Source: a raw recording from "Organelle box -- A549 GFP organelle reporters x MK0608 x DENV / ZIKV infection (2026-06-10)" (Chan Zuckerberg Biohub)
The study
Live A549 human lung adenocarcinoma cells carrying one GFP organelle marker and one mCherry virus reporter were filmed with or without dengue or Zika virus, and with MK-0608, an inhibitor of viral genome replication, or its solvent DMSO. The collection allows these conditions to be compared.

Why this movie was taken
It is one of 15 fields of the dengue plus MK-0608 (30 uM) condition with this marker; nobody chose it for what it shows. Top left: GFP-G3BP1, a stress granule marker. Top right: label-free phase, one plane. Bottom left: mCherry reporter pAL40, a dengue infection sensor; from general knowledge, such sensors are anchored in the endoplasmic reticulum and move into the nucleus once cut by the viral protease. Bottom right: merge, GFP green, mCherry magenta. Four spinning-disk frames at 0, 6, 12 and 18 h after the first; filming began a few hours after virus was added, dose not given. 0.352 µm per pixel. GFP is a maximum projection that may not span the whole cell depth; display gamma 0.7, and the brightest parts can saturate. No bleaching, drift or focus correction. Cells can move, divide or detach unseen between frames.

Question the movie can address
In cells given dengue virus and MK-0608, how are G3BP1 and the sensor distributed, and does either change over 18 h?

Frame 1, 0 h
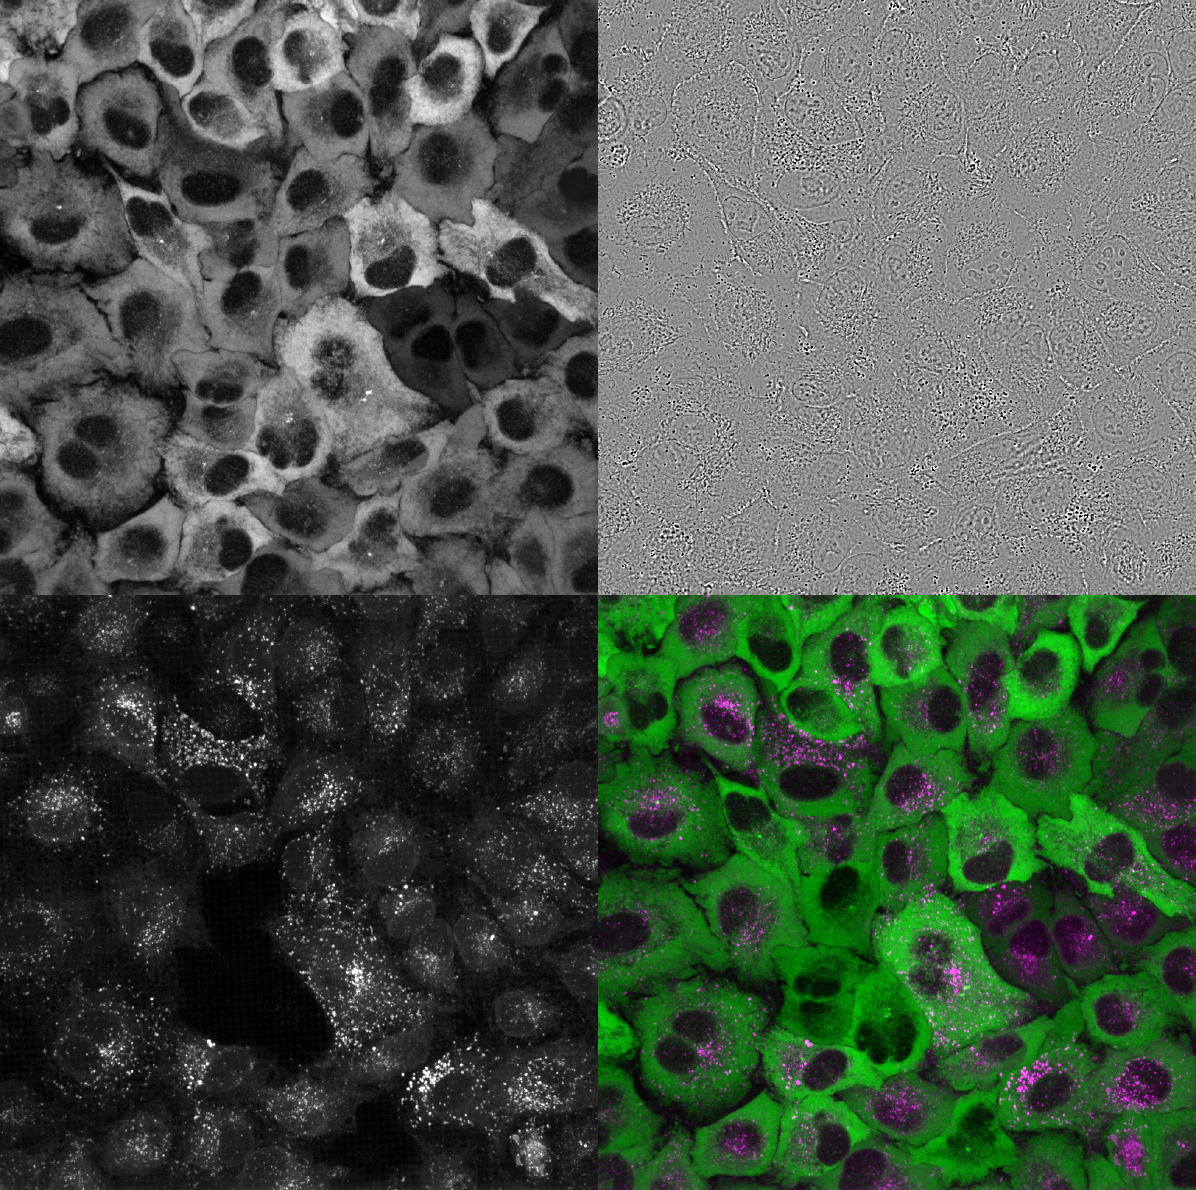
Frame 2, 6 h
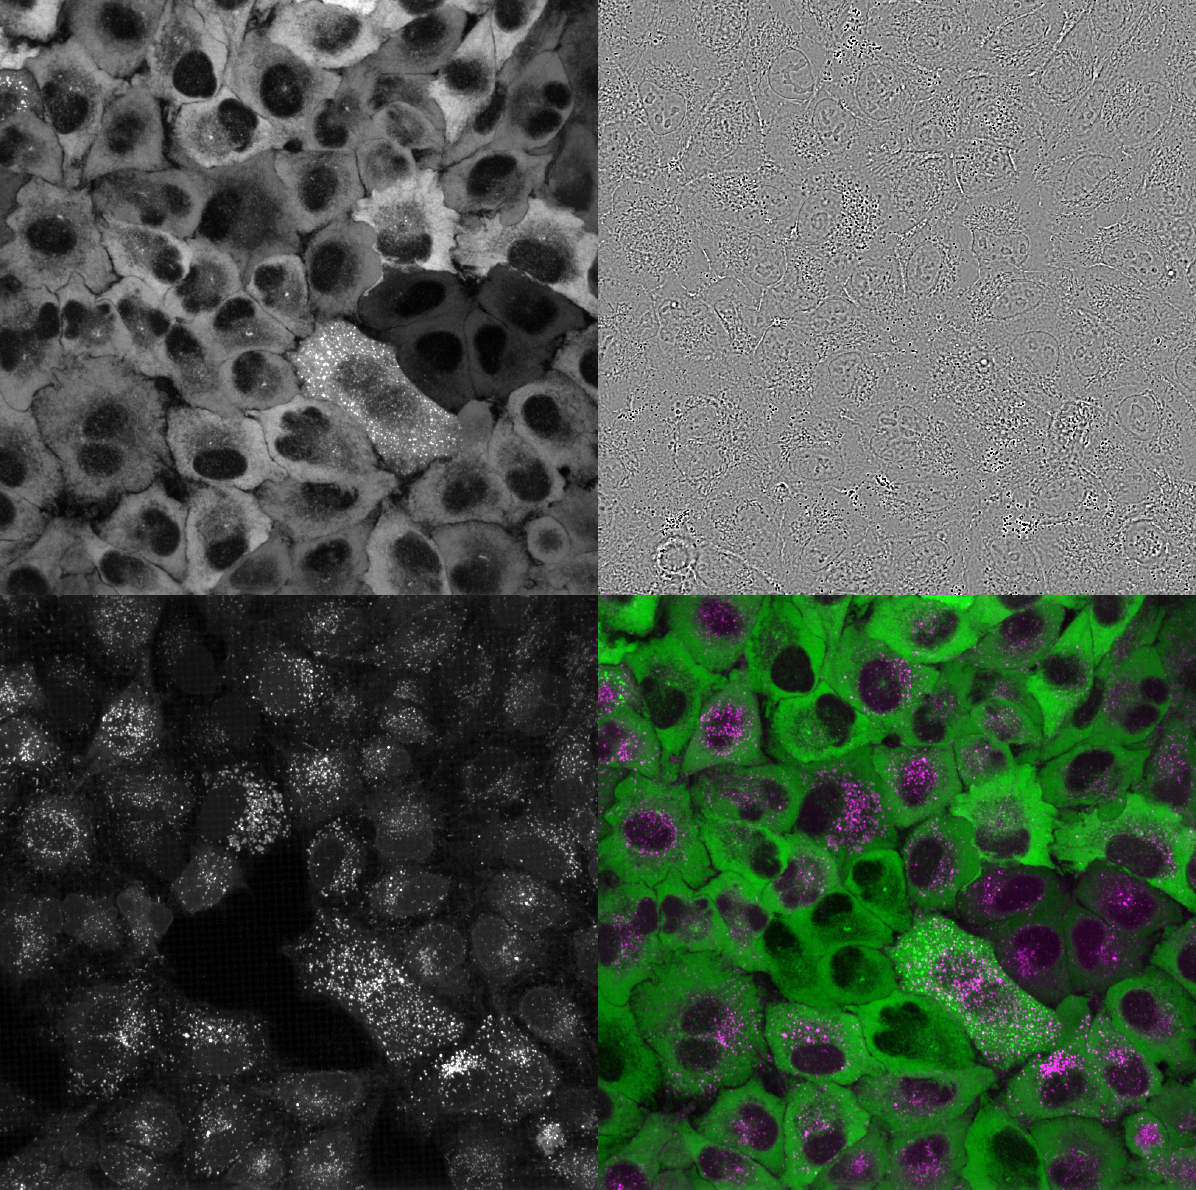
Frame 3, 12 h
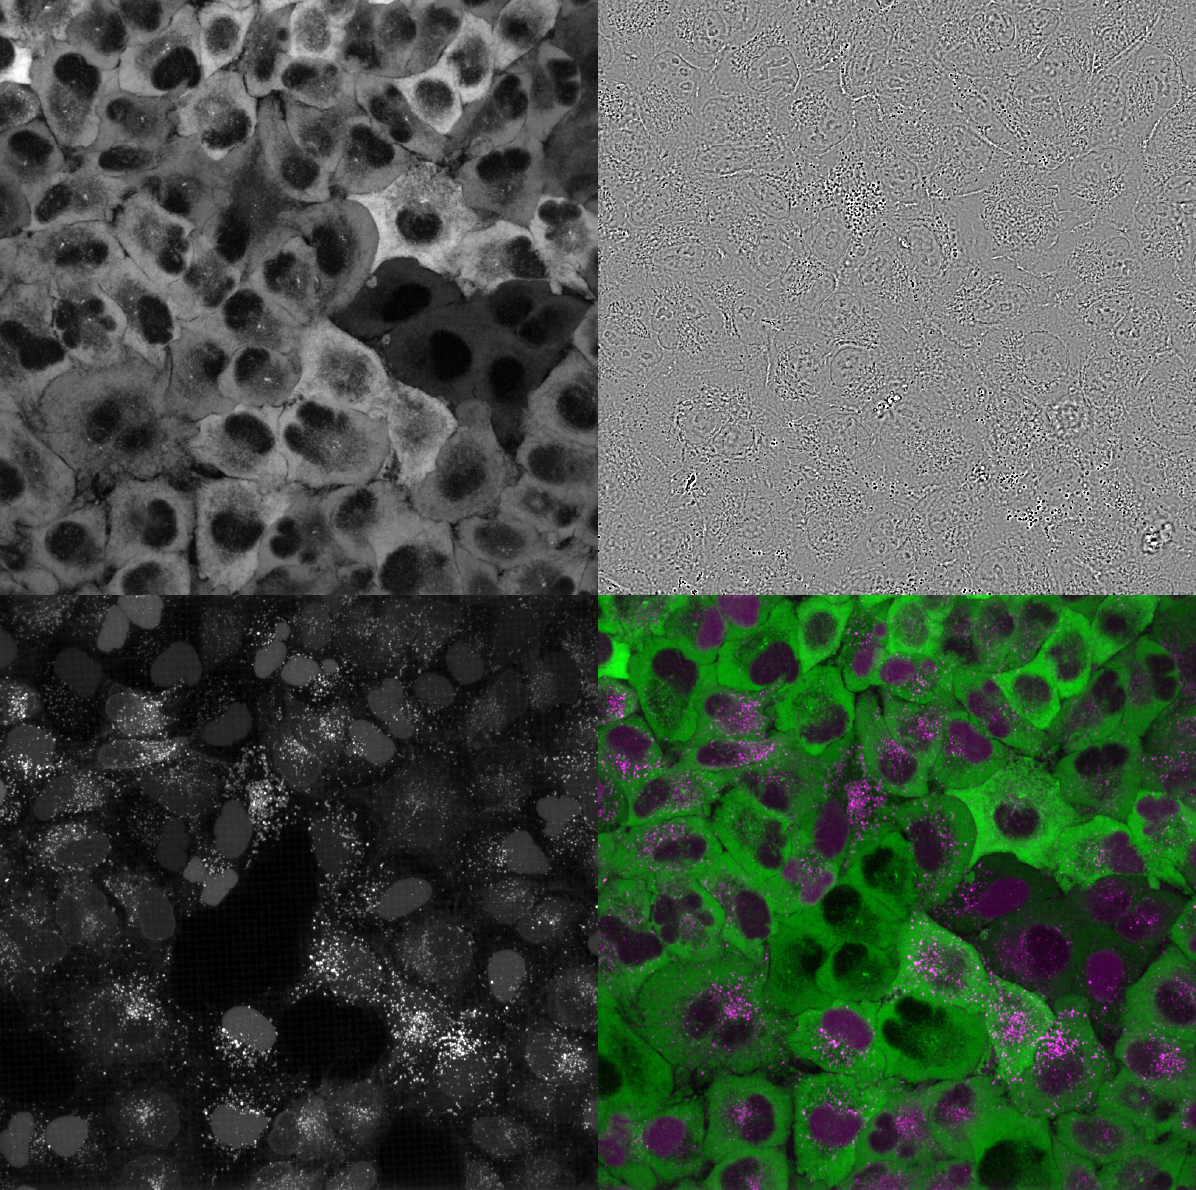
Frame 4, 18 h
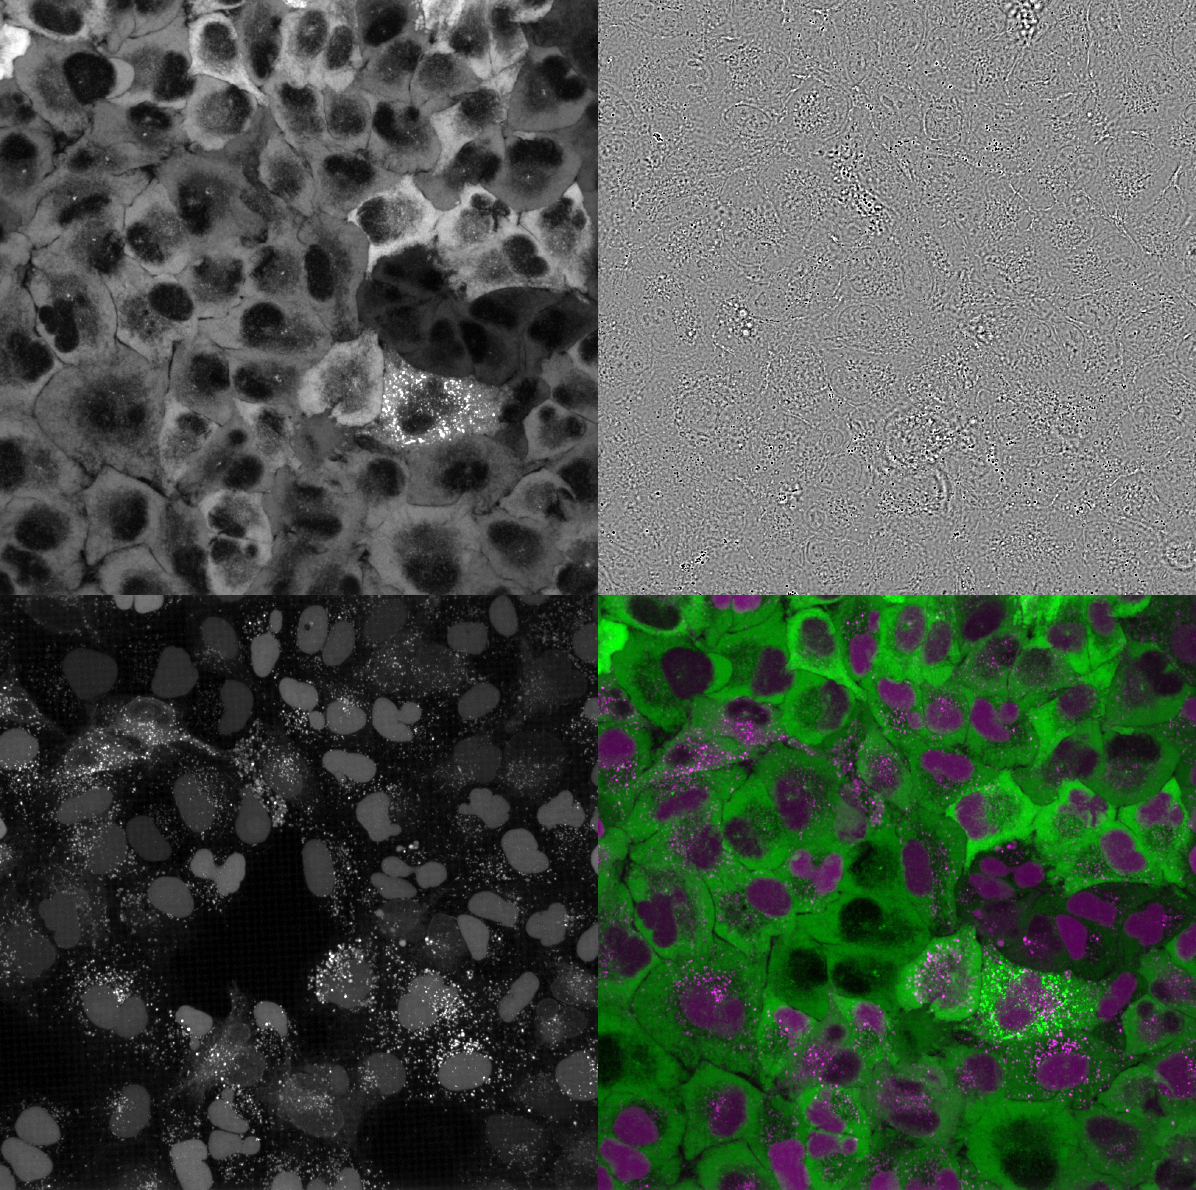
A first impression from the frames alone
Dengue protease sensor releases in most cells despite a polymerase inhibitor, but late. Seen: nuclei show no clear filling at 6 h, about a third are filled at 12 h, and most sensor-expressing nuclei are filled, generally more brightly, at 18 h. Sensor-lacking cells stay dark. From the notes: uninfected fields never fill, and a dengue field with DMSO reaches the 12 h state by 6 h and ends about twice as bright. Established: MK-0608 should block genome amplification but not translation of incoming genomes, and cleavage is irreversible. Inference: either protease from incoming genomes is enough to cut much of the sensor over many hours, or replication leaks through. If the first holds, the sensor integrates entry and translation and is not a readout of replication under this drug.

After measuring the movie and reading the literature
Antiviral-treated dengue cells release sensor about nine hours late
In lung cells given dengue virus and a drug meant to block viral copying, a sensor cut by the virus had still moved into most nuclei by 18 hours (60 of 80 cells in two fields), roughly nine hours later than in cells without the drug; why it still moved was not tested.

What could not be tested comes first. No movie here measures viral RNA, uses a replication-dead virus or varies the dose, there is one well per infected condition, and the time of drug addition is not recorded. The late release is seen; its cause is inferred.

Dengue makes a protease that cuts an ER-anchored red sensor, whose freed part then gathers in the nucleus. MK-0608 should stop the virus copying its genome. In the main field 0 of 31 sensor-positive nuclei were filled at 6 h, 17 of 42 at 12 h and 33 of 38 at 18 h, while the perinuclear pool fell by about half. A second field of the same well gave 0/43, 17/47 and 27/42. At 18 h, two uninfected fields, one with the drug, gave 4 of 94. Stricter thresholds keep a majority in both drug fields and 0/94 in controls; a looser one raises false positives. The few sensor-lacking cells stayed dark, and the G3BP1-poor cluster contained filled nuclei. Without the drug, 44 of 68 nuclei were filled at 6 h and 66 of 73 at 12 h. A maximum projection may raise baseline nuclear signal, but would do so in controls too.

The pooled drug curve lags the DMSO curve by about 9 h. The first reader offered protease from incoming genomes, or leaking replication, without choosing. Nearly nothing is released by 6 h: 3% (-1 to 8%) of the 18 h excess, against 16-50% expected if build-up starts at infection. Input translation of a transfected dengue replicon peaks within 10 h, and published flavivirus EC50s are 5-15 uM, so 30 uM might leave some copying. These favour slowed replication, at about 60%.

Several results speak against certainty. A quadratic build-up starting 2-4 h into filming, with no replication, fits both drug fields. Acceleration is significant pooled and in the main field, not in D_3_15 alone. The slope ratio, 0.73 (0.48-1.09), also permits a half-rate rise. In Vero cells 11 uM nearly abolished Zika antigen. Incoming genomes alone therefore keep about 23%. Late drug addition or unequal virus dose share most of the rest.

The nearest paper opened, PMC9640912, uses the same sensor principle and sees translocation from about 8 h after dengue infection. MK-0608 is known to act on dengue in A549. What is left as new is one well's live record of the lag under the drug. For these fields, sensor timing separates drug from solvent better than final positivity does.

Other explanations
1. Protease from incoming genomes alone (about 23%). Against: only 3% (-1 to 8%) of the 18 h excess is present at 6 h, where a build-up starting at infection predicts 40-50% (linear) or 16-25% (quadratic), assuming filming began 2-6 h after virus; input translation of a transfected dengue replicon peaks within about 10 h. For: my extra test came out in its favour. A quadratic build-up starting 2-4 h after the first frame predicts 2-6% at 6 h and 33-39% at 12 h, and the fields show 3-4% and 33-37%. It therefore needs a late start, not an impossible one.
2. Drug added late, or slow to reach its active form (about 8%). The record does not state addition time. Cannot be tested.
3. Less effective virus dose in the drug well, little drug effect (about 8%). One well per arm, dose not given. Cannot be tested. The two fields in each arm agree.
4. Artefact, toxicity, crowding, bleed-through, focus (about 1%). Against: uninfected drug field, also dense, reads 3/51 at 18 h; sensor-negative nuclei stay dark; ring signal falls as nuclei fill.

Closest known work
Nearest: PMC9640912 (opened, passages and results). Same: ER-anchored, NLS-tagged, dengue-protease-cut live sensor; translocation begins about 8 h after infection, half-maximum about 14 h, mock cells flat. Differs: U2OS, no antiviral in the passages read. It reports a linear increase in infected cells, whereas the drug curve here accelerates when pooled.
PMC4862633 (opened). Same compound (7DMA = MK-0608); flavivirus EC50 5-15 uM; adding it could wait to about 10 h with little loss against Zika; 11 uM almost abolished Zika antigen in Vero, which argues against an easy leak. Differs: Zika, Vero, no sensor.
PMC12928577 (opened by keyword). MK-0608 active on DENV2 in all lines tested including A549. Differs: fixed antigen endpoint; A549 potency is in a supplement I did not see.
PMC4885077 (opened). Dengue replicon luciferase with an input-translation peak in the first 10 h, then a replication peak. Differs: transfected RNA.
PMC5697845 (not opened, abstract opening only). Dengue protease-activated nuclear sensor for titration.
Left as new: a live measure of the lag of such a sensor under MK-0608, in one well.

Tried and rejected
An mCherry-only plateau-nucleus count did not separate filled from unfilled nuclei in uninfected controls, so it was dropped. The first tally included sensor-negative cells and small false objects and was replaced by a check. A looser threshold (ratio > 1.5, excess > 4) marks 4-14 nuclei per uninfected field and was rejected; stricter ones keep the result. My earlier statement that the curve speaks clearly against incoming genomes was narrowed after the lag test. Drug-induced filling, bleed-through, repeated frames and saturation were checked and rejected. GFP sharpness is stable in the drug fields but rises in DMSO dengue fields, perhaps from G3BP1 granules visible in a check. Cells were not tracked across 6 h gaps. The box on the G3BP1-poor cluster overlapped other cells, so that claim rests on views 17 and 18.

